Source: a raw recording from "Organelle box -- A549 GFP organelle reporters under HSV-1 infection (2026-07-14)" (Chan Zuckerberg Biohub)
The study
Live human A549 lung adenocarcinoma cells, each well carrying one GFP-tagged organelle marker, are left uninfected or infected with mCherry-tagged herpes simplex virus 1 (HSV-1) at MOI 3 and filmed on a spinning-disk confocal.

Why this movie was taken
It is one of 32 infected fields (wells C6, D6) with this marker; 17 uninfected fields (A6, B6) are controls. The collection follows organelle reporters with and without infection; this field was not chosen for what it shows. Top left: GFP-ATP1B3, a plasma membrane marker, as a maximum projection that may not span the cells' whole depth. Top right: label-free phase, one plane. Bottom left: the virus's mCherry, which fills infected cells, one plane. Bottom right: Hoechst (DNA), one plane. There are 6 frames, at 0, 3, 6, 9, 12 and 15 h after virus was added; 0.351 µm per pixel. Cells can move, divide or detach unseen between frames. Fluorescence has fixed contrast and gamma 0.7, and the brightest parts can saturate. Bleaching, drift and focus are uncorrected. Fields of one well may overlap and are not independent replicates.

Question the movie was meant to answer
Do the ATP1B3 signal, cell shape, nuclei and viral mCherry change over 15 h after HSV-1 is added, and if so when and in which cells?

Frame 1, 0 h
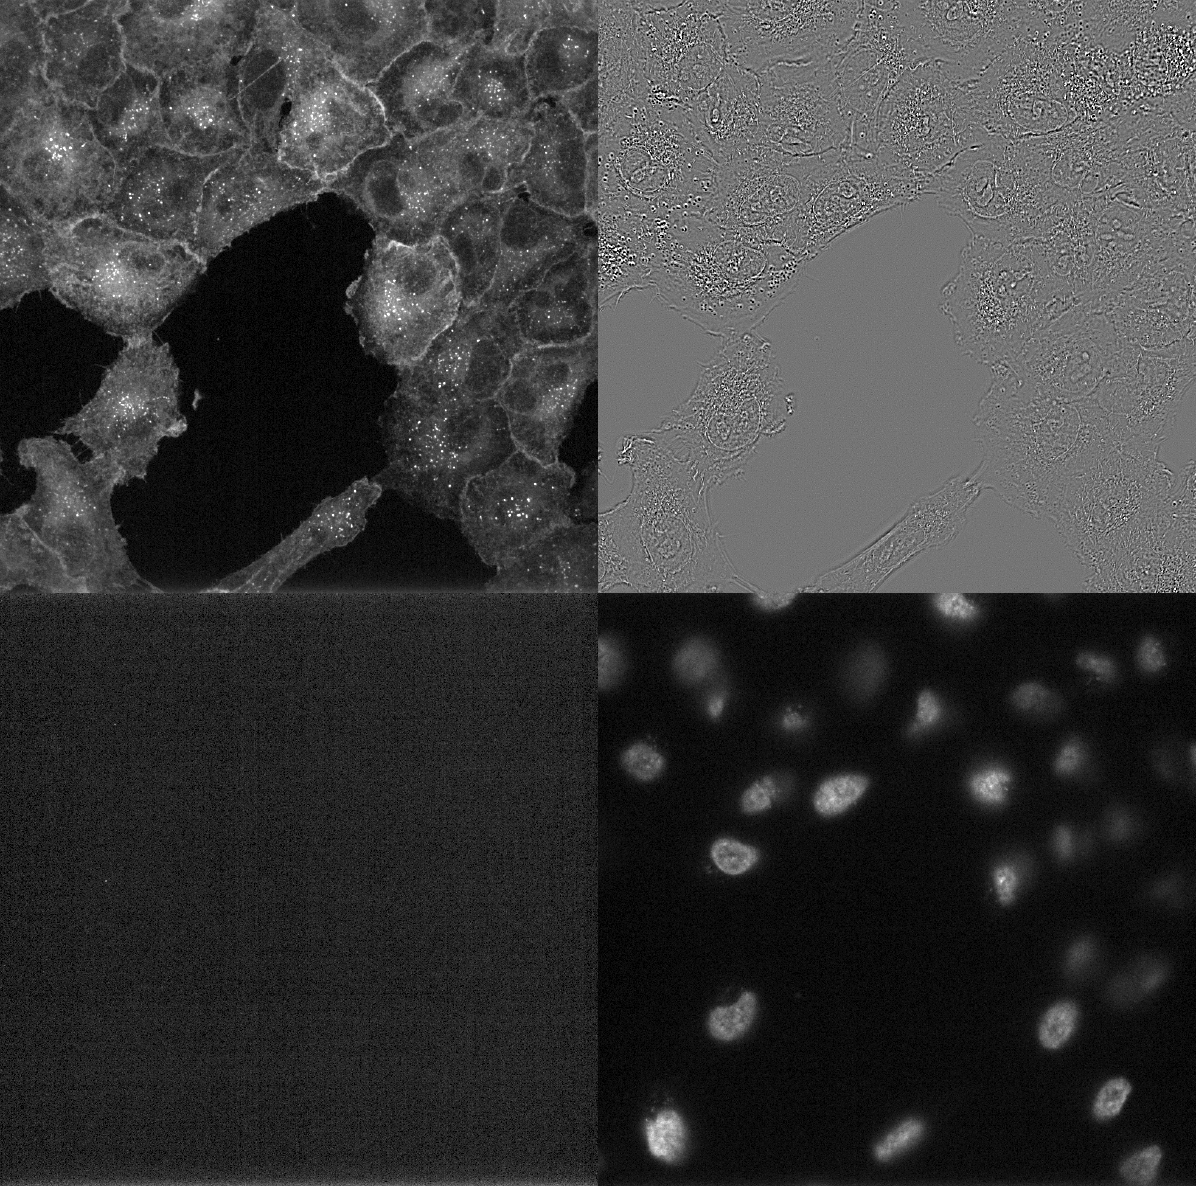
These A549 cells are lung epithelial cells growing as a spread, incomplete sheet. Each carries GFP-ATP1B3, the β3 subunit of the Na⁺/K⁺-ATPase. β subunits help fold the pump's catalytic α subunit and escort it from the ER to the plasma membrane, where the pump maintains the ion gradients that set cell volume and membrane potential. HSV-1 fuses with the cell, delivers its DNA to the nucleus and takes over transcription there; later it remodels membranes, adhesion and the cytoskeleton. The experiment asks whether the pump's distribution, cell shape and nuclei change as viral mCherry appears.

At 0 h the cells look uninfected. mCherry is at background, as expected before viral genes can be expressed, so this cannot show which cells have taken up virus. ATP1B3 outlines cell-cell borders and covers the flat cell surfaces, while bright puncta cluster beside many nuclei, probably endosomes, lysosomes or secretory carriers holding the tagged subunit. Marker level varies between cells before any infection effect. Cells facing the cell-free gap are well attached, with ruffled edges and fine protrusions, and one is stretched into a spindle. Hoechst shows mostly oval nuclei with textured chromatin, one of them deeply notched; the dimmer ones probably lie outside the single plane.

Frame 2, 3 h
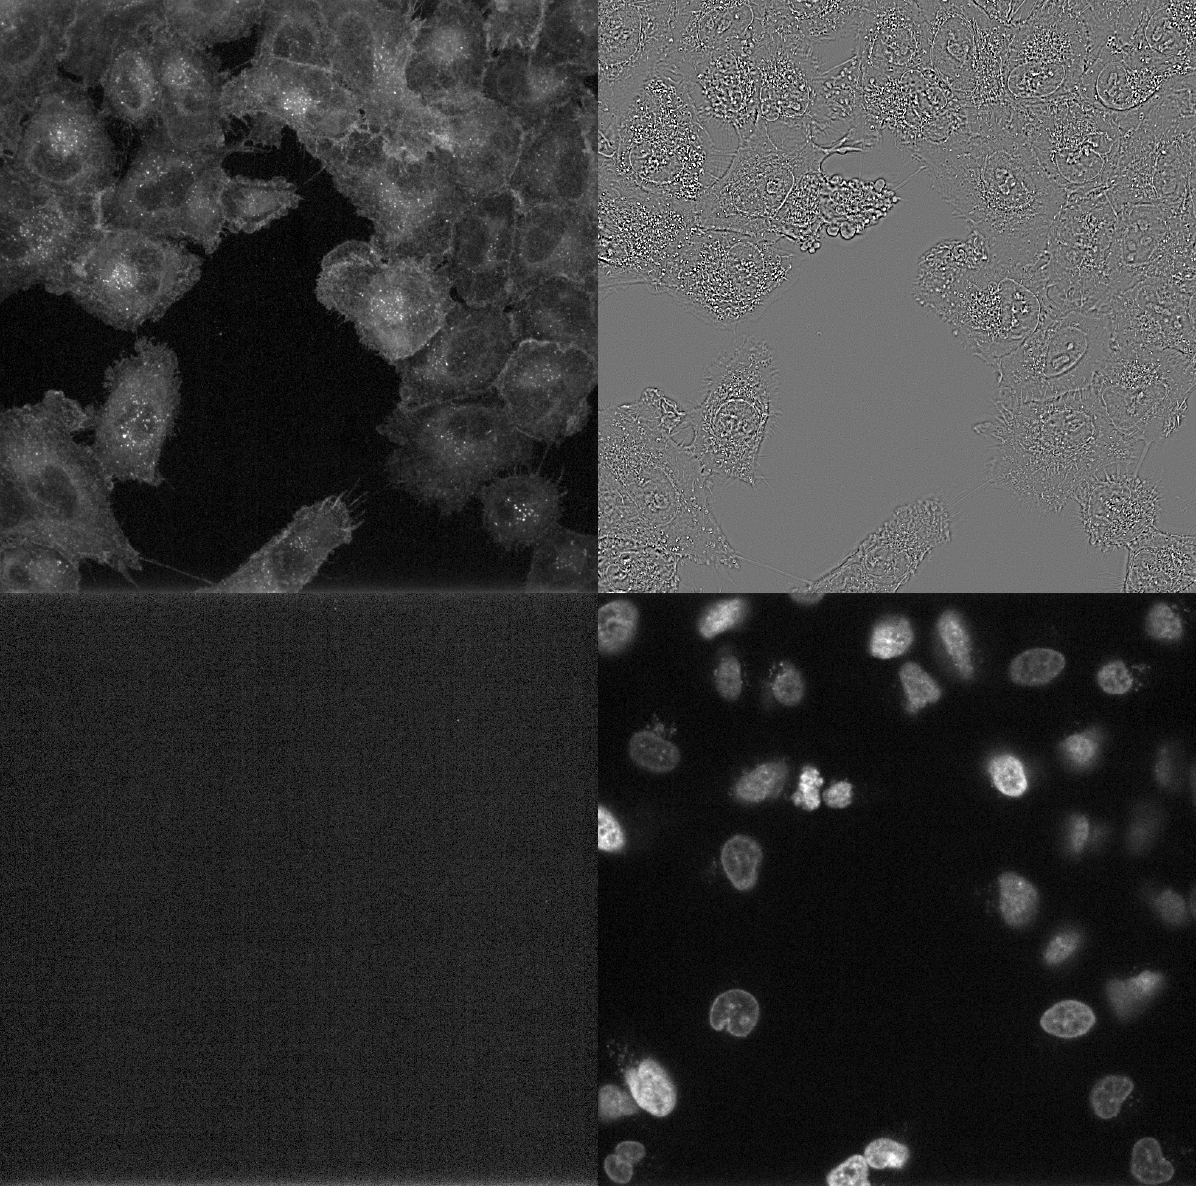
The sheet is loosening at its free edge before any reporter-visible infection. mCherry is still at background, so viral expression is below detection and these changes cannot be assigned to infected cells. The isolated cell beside the gap has lost its narrow contact with the cell above. The spindle cell has pulled back from its neighbour and carries fine projections, and a cell at the lower edge of the sheet has drawn in, leaving spiky, probably retraction, fibres. Total cell cover barely changes, whereas sheets in three uninfected fields spread into their gaps over the same 3 h. Early infection could therefore already be slowing spreading, but another infected field did still close its gap, so ordinary variation in A549 motility remains possible.

ATP1B3 falls by about a quarter, with less distinct borders and mostly fainter puncta. The same signal falls by about a tenth or less in the uninfected fields, so bleaching probably explains only part of it; redistribution or reduced supply of the β3 subunit is possible.

One gap-edge cell is shrunken and blebbed, and the oval nucleus it held at 0 h is now two unequal, lobed, condensed chromatin masses. Abnormal mitosis, in which a dividing cell can also bleb, and apoptosis both fit. Elsewhere nuclei remain intact. Their sharper rims and inner spots probably reflect a better focal plane, since uninfected nuclei in focus look similar, so they are not yet evidence of virus-driven chromatin margination.

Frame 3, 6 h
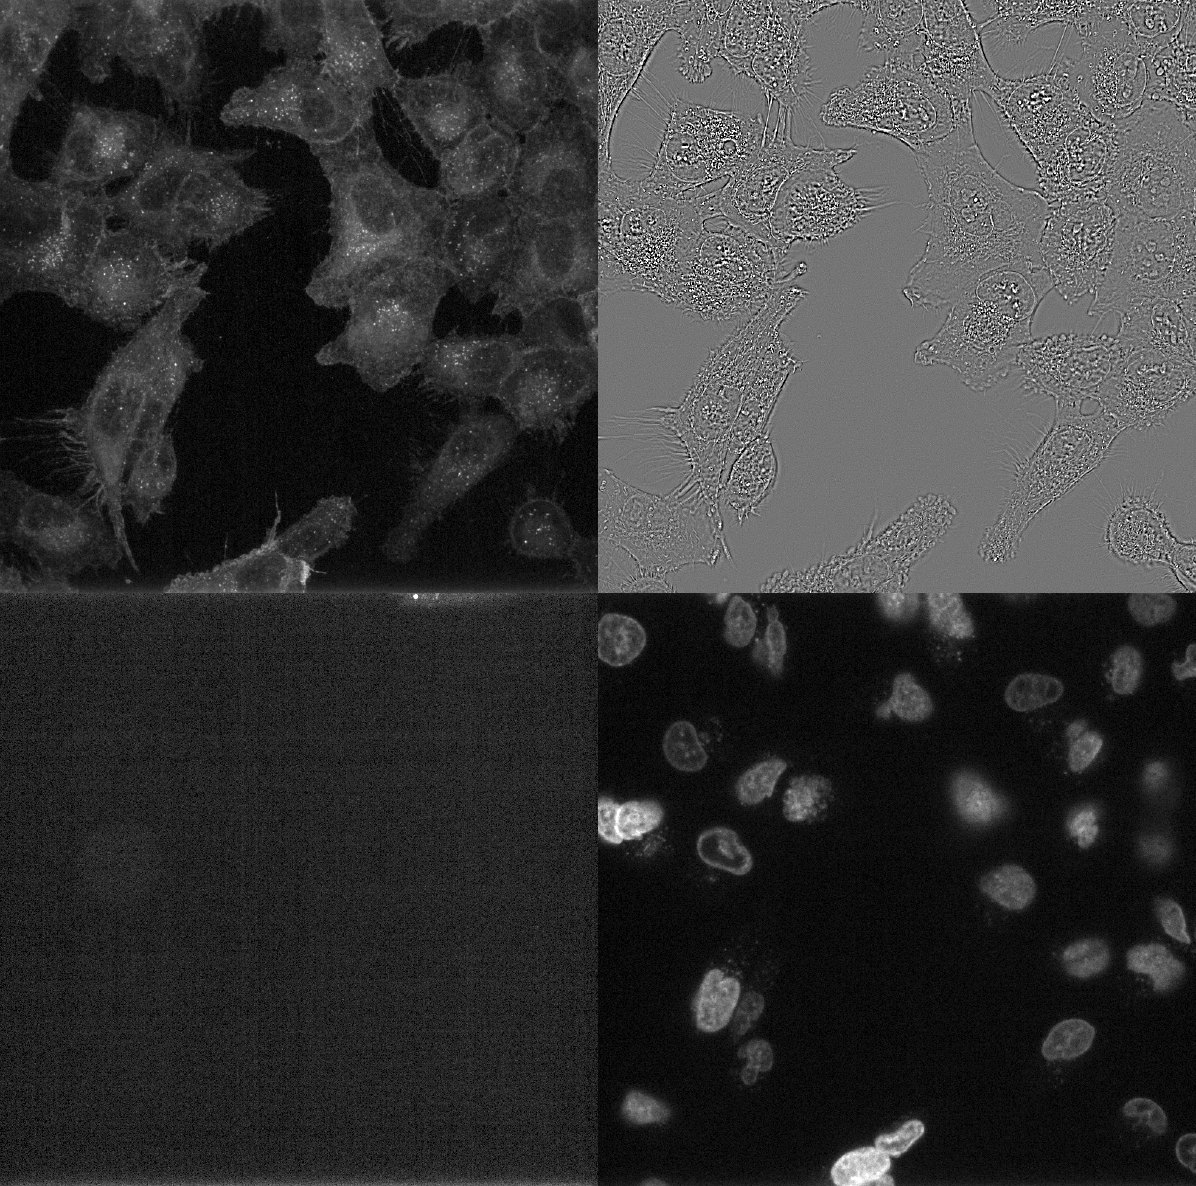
Viral gene expression is now detectable. mCherry appears as a faint diffuse haze over one cell on the left bank of the gap, with a brighter source at the upper field edge. In that left cell, chromatin that was fairly even at 3 h now forms a rim and an inner clump around a Hoechst-poor zone. HSV-1 replication compartments displace host chromatin this way, beginning around 4 h in Vero cells [PMC6832731], so viral DNA synthesis has probably begun there. An upper-right nucleus is already divided by Hoechst-poor patches and a lower-right one has a hollow, curved outline, both without visible mCherry, so infection has probably advanced below detection in other cells.

The sheet has opened further: cells have separated, leaving gaps bridged by thin strands, and several have elongated or carry long, probably retraction, fibres. Uninfected sheets are instead closing their gaps by this time, so ordinary motility alone is an unlikely cause. Most of the separating cells lack visible mCherry; they may be infected below detection or responding to infected neighbours. ATP1B3 remains on surfaces and puncta, but its borders are less continuous and its level is a little over half that at the start, while uninfected fields keep roughly three-quarters or more.

The blebbed cell's position now holds a spread cell with one speckled, irregular nucleus. If it is the same cell it has survived, so an abnormal mitosis that ended without separating two daughters fits better than apoptosis.

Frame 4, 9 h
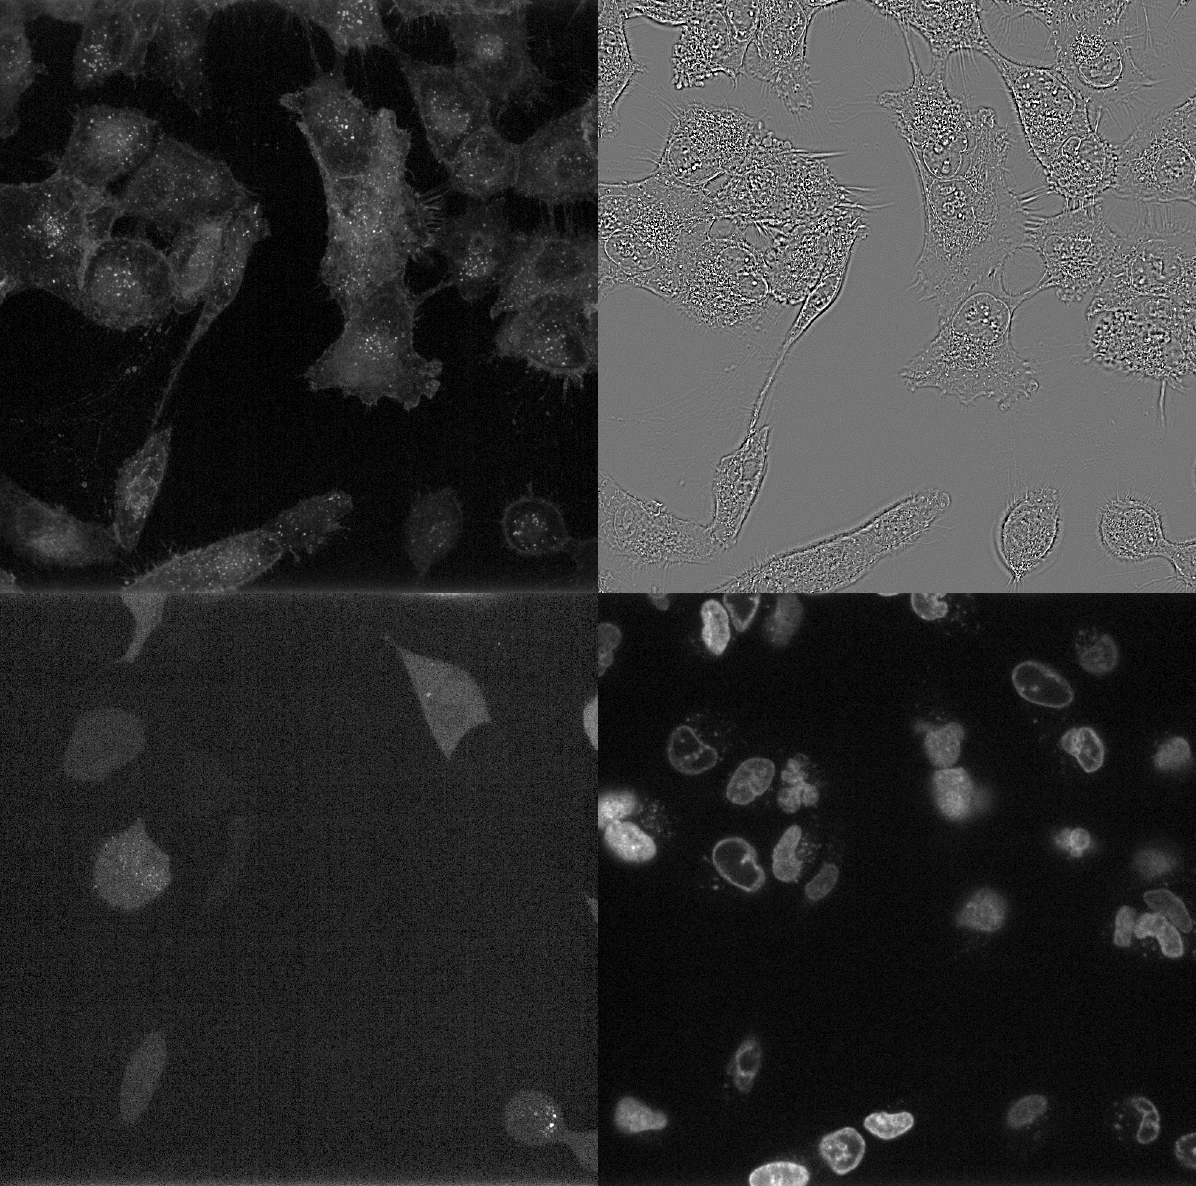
Infection is now well established, but unevenly. mCherry has brightened in the left-bank cell first seen at 6 h and appeared in several others across the field, including two only faintly positive cells at the edge of the left cluster. In the clearly mCherry-positive cells whose nuclei are in focus, Hoechst is pushed into a rim and a few inner clumps around a hollow interior. This strengthens the reading of expanding viral replication compartments. The upper-right and lower-right nuclei that were patterned at 6 h without visible mCherry now lie in positive cells, so chromatin displacement can precede detectable reporter. Most mCherry-negative nuclei remain textured.

Cell shape tracks mCherry poorly. Some positive cells stay spread, while a mCherry-negative cell at lower right has drawn in from elongated to a small oval. At lower left, two cells seem to have migrated into the upper cluster; one, faintly mCherry-positive, trails a long tail toward a shrunken, brighter mCherry-positive cell left behind, so an infected cell can still be motile.

ATP1B3 persists on surfaces and puncta, but its level is now under half that at 0 h, while uninfected fields keep about three-quarters or more. The loss is similar in mCherry-positive and -negative cells. Bleaching alone is therefore an insufficient explanation; a decline linked to infection of the culture, beginning before visible mCherry, is likely, through reduced synthesis or faster turnover. Contacts between cells continue to open.

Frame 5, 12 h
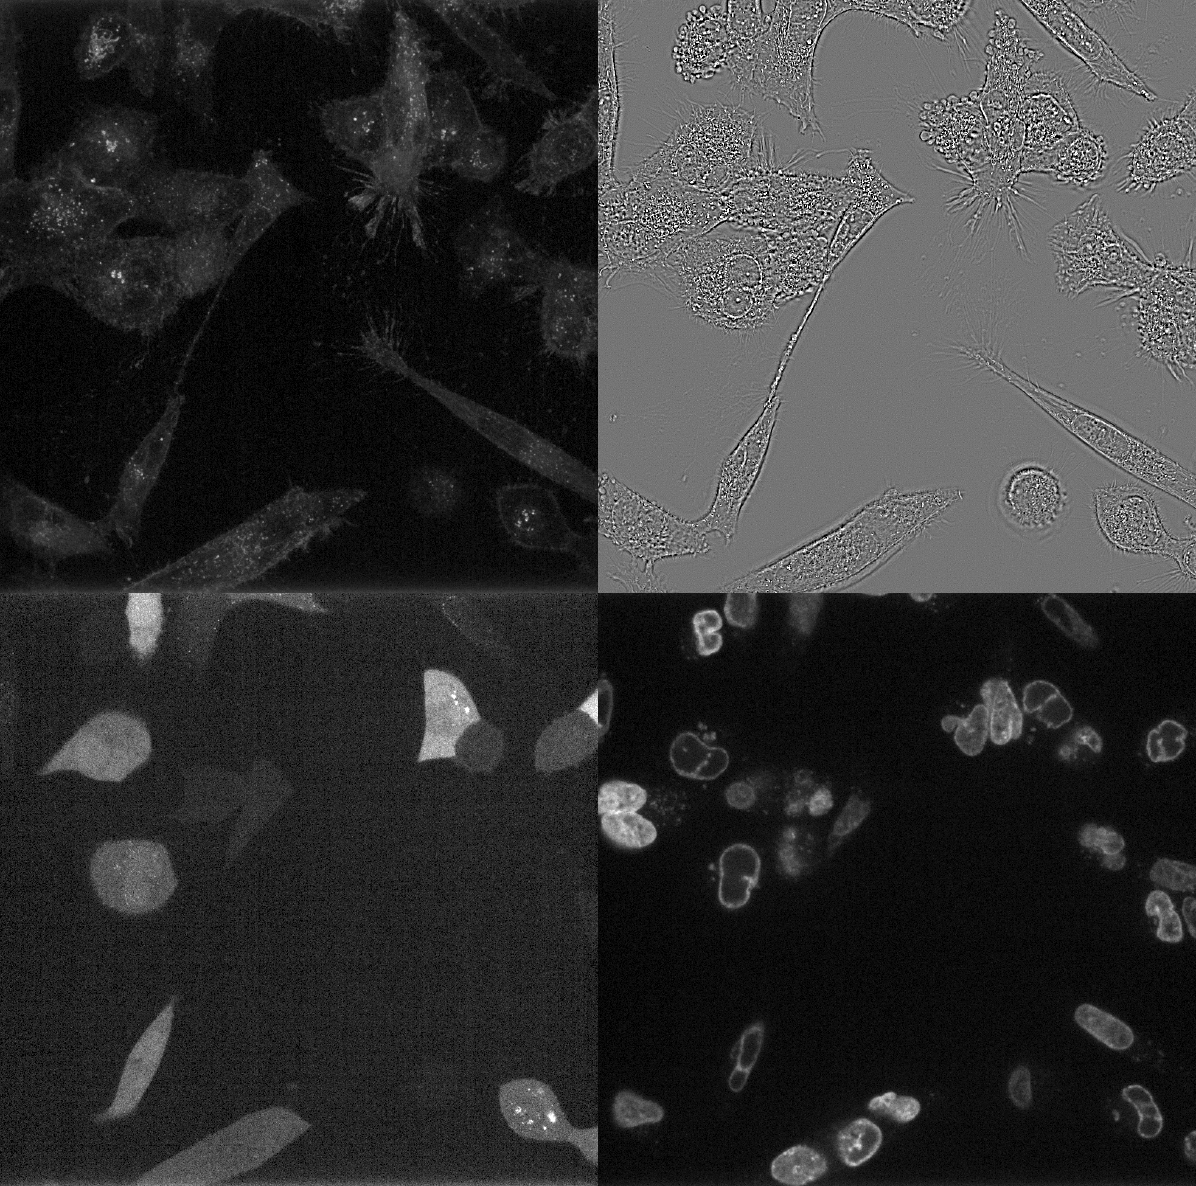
Infection has moved into strong viral gene expression and is reaching more of the visible cells. mCherry is brighter in the cells positive at 9 h and newly appears in others, including the elongated stretch of cell at the lower edge; its far tip is apparently a separate cell that is still negative. One nucleus in the positive stretch already had inner chromatin clumps at 9 h, again suggesting that nuclear change precedes detectable reporter. Nuclei of strongly positive cells are now large and hollow, with host DNA confined to thin rims and septa, as expected if replication compartments enlarge and press together.

ATP1B3 is down to about a quarter of its 0 h level, against about two-thirds or more in uninfected fields, and the remaining signal is similar in mCherry-positive and -negative cells. Several positive cells gather it into fewer, larger clusters beside the nucleus. This may reflect altered endosomal or Golgi trafficking: in HSV-1-infected fibroblasts early endosomes concentrate beside the nucleus as late genes come on [PMC7948757]. In two cells mCherry puncta lie nearby, so shared lysosomal material or autofluorescence is possible.

Shape still tracks mCherry poorly: the negative central cells retract into the upper cluster, leaving a fan of fibres. The oval cell, negative at 9 h, has rounded up and now shows mCherry just above background, so its shrinkage preceded detectable reporter and was probably an early effect of infection. The lower central cell probably migrated away, becoming the negative spindle.

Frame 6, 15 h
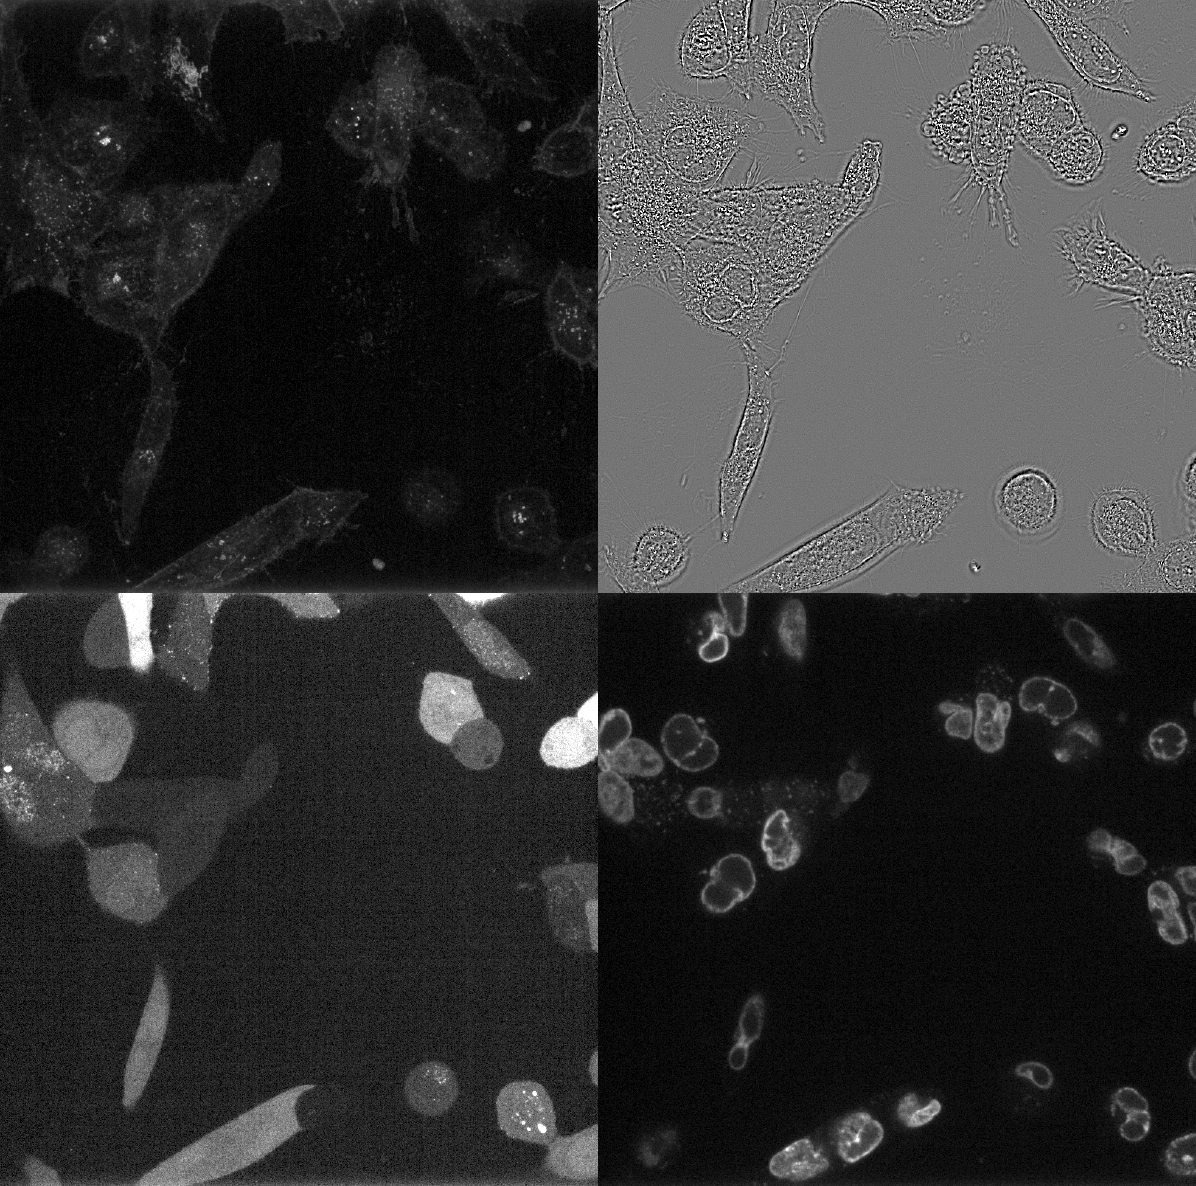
Infection has spread to most visible cells, which now differ mainly in how far it has advanced. mCherry newly appears in the broad left-edge cell and brightens in the lower round cell and the upper-right spindle. The round cell's nucleus is now hollow with a chromatin crescent. Its sequence of shrinkage, rounding with barely detectable mCherry, then clear mCherry supports rounding as an early effect of infection, so shape was less independent of infection than mCherry suggested.

The central cells remain without clear mCherry but lose most of their fibre fan, and one nucleus shows rims and septa, perhaps early replication compartments. Another negative cell, at lower left, rounds up. The lower-right spindle has left its position, by migration or detachment.

ATP1B3 still outlines some rounded, positive cells, so surface protein is not wholly lost, although the signal is about a fifth of that at 0 h while uninfected fields keep around four-fifths. A newly bright cluster in an upper positive cell fits altered trafficking.

Sharp mCherry boundaries divide most neighbours, including two unequal levels within the faint part of the left cluster, giving no sign of widespread fusion or lysis. At the left edge, however, one continuous mCherry area holds a hollow nucleus and two textured ones, which could be overlapping cells or a local fusion.

